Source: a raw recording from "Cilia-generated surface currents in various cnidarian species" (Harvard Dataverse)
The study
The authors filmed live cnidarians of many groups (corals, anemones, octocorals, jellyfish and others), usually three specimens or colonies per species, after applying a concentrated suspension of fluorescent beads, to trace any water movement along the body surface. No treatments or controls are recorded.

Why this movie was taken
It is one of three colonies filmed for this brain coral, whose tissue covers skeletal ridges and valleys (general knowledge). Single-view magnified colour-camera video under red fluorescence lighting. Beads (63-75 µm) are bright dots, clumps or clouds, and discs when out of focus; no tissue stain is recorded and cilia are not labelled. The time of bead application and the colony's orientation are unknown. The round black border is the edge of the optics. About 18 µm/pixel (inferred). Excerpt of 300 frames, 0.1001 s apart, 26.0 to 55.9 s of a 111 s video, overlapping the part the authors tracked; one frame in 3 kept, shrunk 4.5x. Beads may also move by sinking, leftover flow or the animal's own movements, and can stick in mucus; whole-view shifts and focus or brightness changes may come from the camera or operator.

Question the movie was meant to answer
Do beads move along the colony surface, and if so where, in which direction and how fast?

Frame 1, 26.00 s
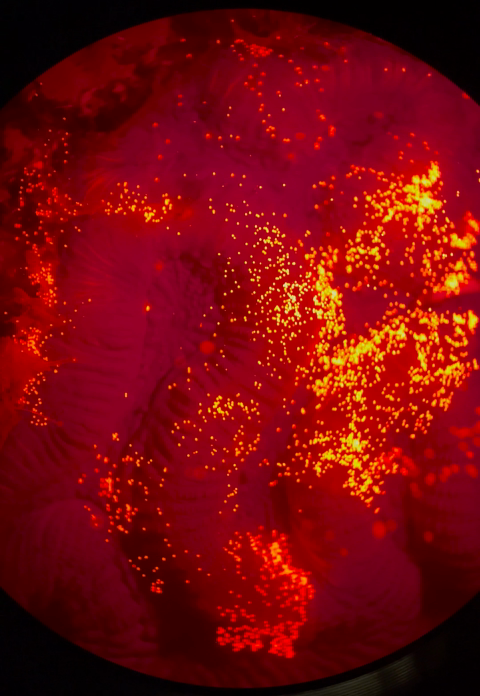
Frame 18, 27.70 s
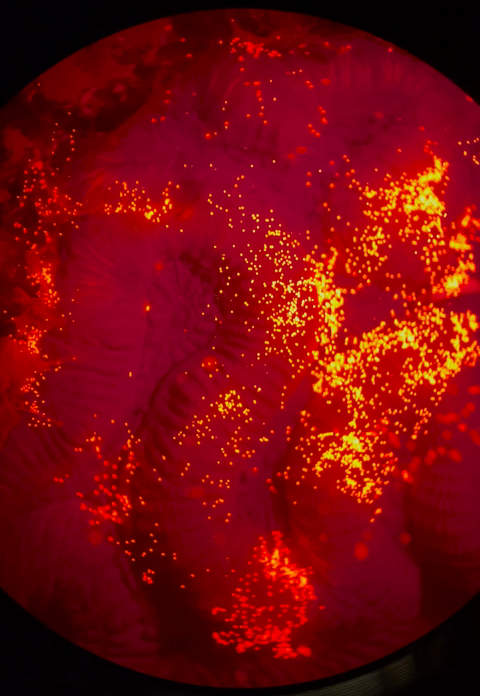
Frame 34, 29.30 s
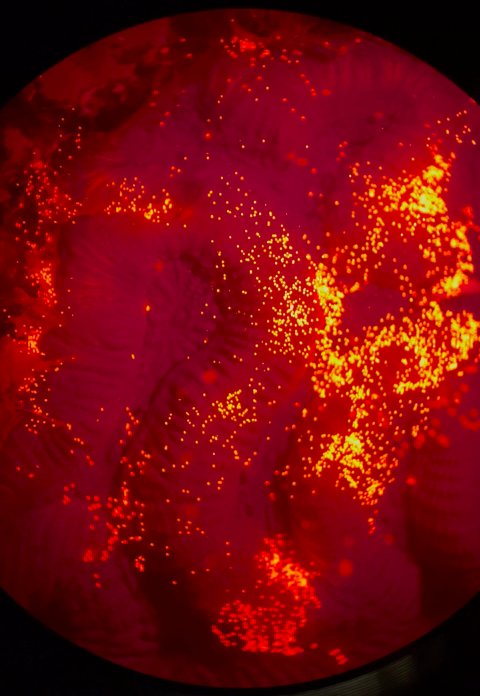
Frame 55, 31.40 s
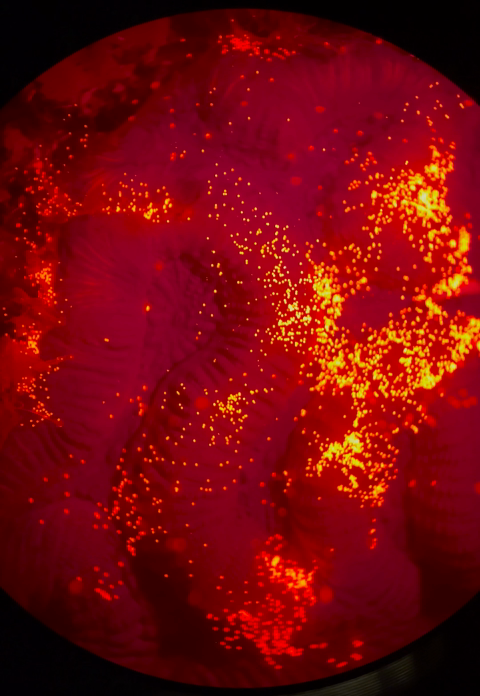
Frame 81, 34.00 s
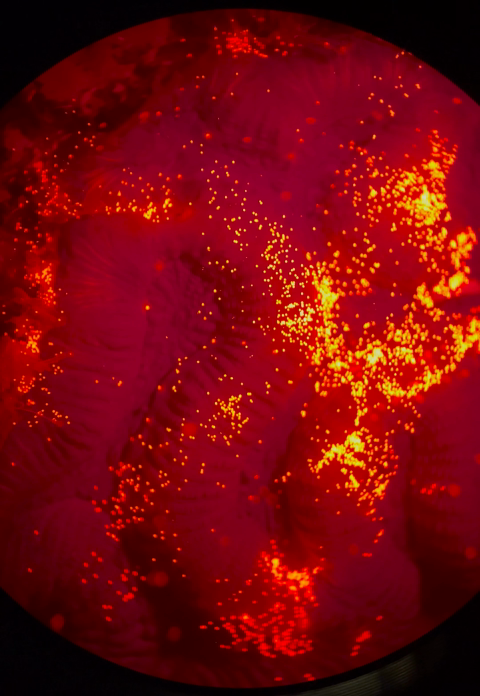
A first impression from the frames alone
A diffuse bead cloud condenses into a fork, two strands, and then one long narrow filament. Seen: a broad cloud at 26 s sharpens to a Y by about 35-36 s, two near-parallel strands by 39 s, one strand by 41.6 s, and a narrow oblique arm from about 46 s that advances while loose beads stay scattered at its base. Passive dispersal should blur a cloud, so either flow converges on a line or a cohesive material gathers the beads. Inference: mucus could be drawn into a string, as corals are known to do when shedding particles. Alternatively the filament may mark an attracting line in the flow, through which beads pass.

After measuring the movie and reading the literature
Loose beads on brain coral gather into string
On one living brain coral, part of a loose patch of beads gathered over 30 seconds into threads that joined and were carried off as one slowly stretching string; currents helped to gather them, but whether mucus held them together was not tested.

What could not be tested comes first: no mucus label, no stopped cilia, no depth, no bead-only control. In this movie the separation-matched velocity test does not show the string to be more coherent than the loose beads beside it (1.10 [0.80-1.54] against 1.41 [0.98-1.66] px/s).

The event itself is plain, once, in one of three colonies. A cloud at the end of a coral ridge becomes a Y by frame 100, two strands by 120-135, one bent strand by 157 and an oblique thread later. The camera barely moves. Bead light is roughly constant while the area holding half of it falls about 29%, so the gathering is partial and a loose cloud remains. The two strands are the broken arms of the Y; the left slides down to meet the right near frame 150. Because the view is a single projection, overlap at different depths could exaggerate that joining. The thread then lengthens and moves off at about 0.08 mm/s.

Is it a line that beads pass through, or a thing that travels? A fixed line is excluded: its features move together, a side spur is carried along, and 0 of 15 touching tracks passed through. It is not rigid, stretching by about 3-9% in 2 s.

Flow contributes. Near the forming strands bead motion converges at 0.035-0.065 per second, although nearby windows include positive values. So the argument that passive transport can only blur a cloud fails.

Are the beads also bound? For: 0 of 11 close pairs in the string separated, against 23 of 48 loose pairs in the same region, a small sample with possible depth mixing. In colony #2 the strands move out of step with loose neighbours (1.38 within, 2.97 px/s across). Against: the overlapping velocities in this movie; colony #1, whose loose line gives a similar though smaller difference (2.08 and 2.63 px/s), so the test is not specific; 4 of 37 tracks passing through colony #2's strand and its weak pair test. I put convergence plus binding at about 52%, flow alone at 32%, bead stickiness without mucus at 12%.

The source paper (PMC13111671) analyses converging flow in this dataset and mentions slime as a possible cause of coherent structures, but the passages I read do not describe this event. Particle-laden mucus strings compacted by cilia and currents are known in Lophelia (PMC4740404), which cites converging currents rolling filaments into bundles. What is left is one measured time course in a brain coral, and a caution that clumped beads may not be independent water tracers. A mucolytic and beads imaged at several depths would settle it.

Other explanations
1. Flow alone, a moving line of unlinked beads: about 0.32. For: negative divergence; separation-matched velocity mismatch overlaps with that of loose neighbours; a loose line in colony #1. Against: 0 of 11 against 23 of 48 pairs separating, retained kinks and spur, colony #2 strands out of step with neighbours. The reader's premise that passive transport should blur a cloud is wrong: straining flow draws clouds into filaments, and beads of 1.09 g/cm3 kept near a surface can collect where water turns upwards.
2. Bead-to-bead sticking without mucus: about 0.12. For: no mucus label, very dense bead patches. Against: beads were Tween 80-coated and washed. Not excluded.
3. Fixed attracting line that beads pass through: about 0.02. Contradicted by the kymograph and 0 of 15 passing tracks.
4. Camera, focus, or overlap in the single projected view: about 0.02 as the whole cause. Drift is at most 0.2 px. Overlap at different depths could exaggerate the joining of the strands and cannot be fully excluded for that step.

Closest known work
Nearest: PMC4740404 (opened), Lophelia pertusa, holographic microscopy. Same: added particles elicit mucus strings, often visible through trapped particles, moved by turbulence and cilia, compacted and detached; the connecting mucus was not visible even there. It cites Lewis and Price for converging currents that roll mucus filaments into bundles carrying particles off polyps. Differs: a cold-water coral; no bead-by-bead tracking of condensation in the passages read. Left as new: a measured time course of threads forming and joining in one brain-coral movie.
PMC8795188 (opened), Stylophora pistillata: released mucus strands trap microplastics and sediment and slough off. Differs: no string kinematics in the passages read.
PMC13111671 (opened), the source paper: same movies and flow analysis; no string test found.
PMC7200650 (not opened, abstract): ciliary vortices in Porites lutea; flow only.
The 14-species coral surface-flow paper cited as ref. 10 was not found and was not read.

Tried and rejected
Fixed flow-through line: rejected. Camera shift: rejected. My first velocity comparison used unequal separations (8.7 against 12.0 px in this movie); matched, with each track pair counted once, the difference in this movie is not resolved. The first pair-separation test (8% of 26 against 30% of 115) counted the same pairs repeatedly and used a wider loose region; replaced by 0 of 11 against 23 of 48 unique pairs. Rigid body: rejected, a 60-frame affine fit gives r 0.74 and 23% extension. Later and neighbouring gradient windows include positive divergence, e.g. +0.053 per s at (295,580) in frames 61-110 and +0.016 at (280,630) in frames 111-160, so convergence is local to the forming strands, and some windows have large residuals.

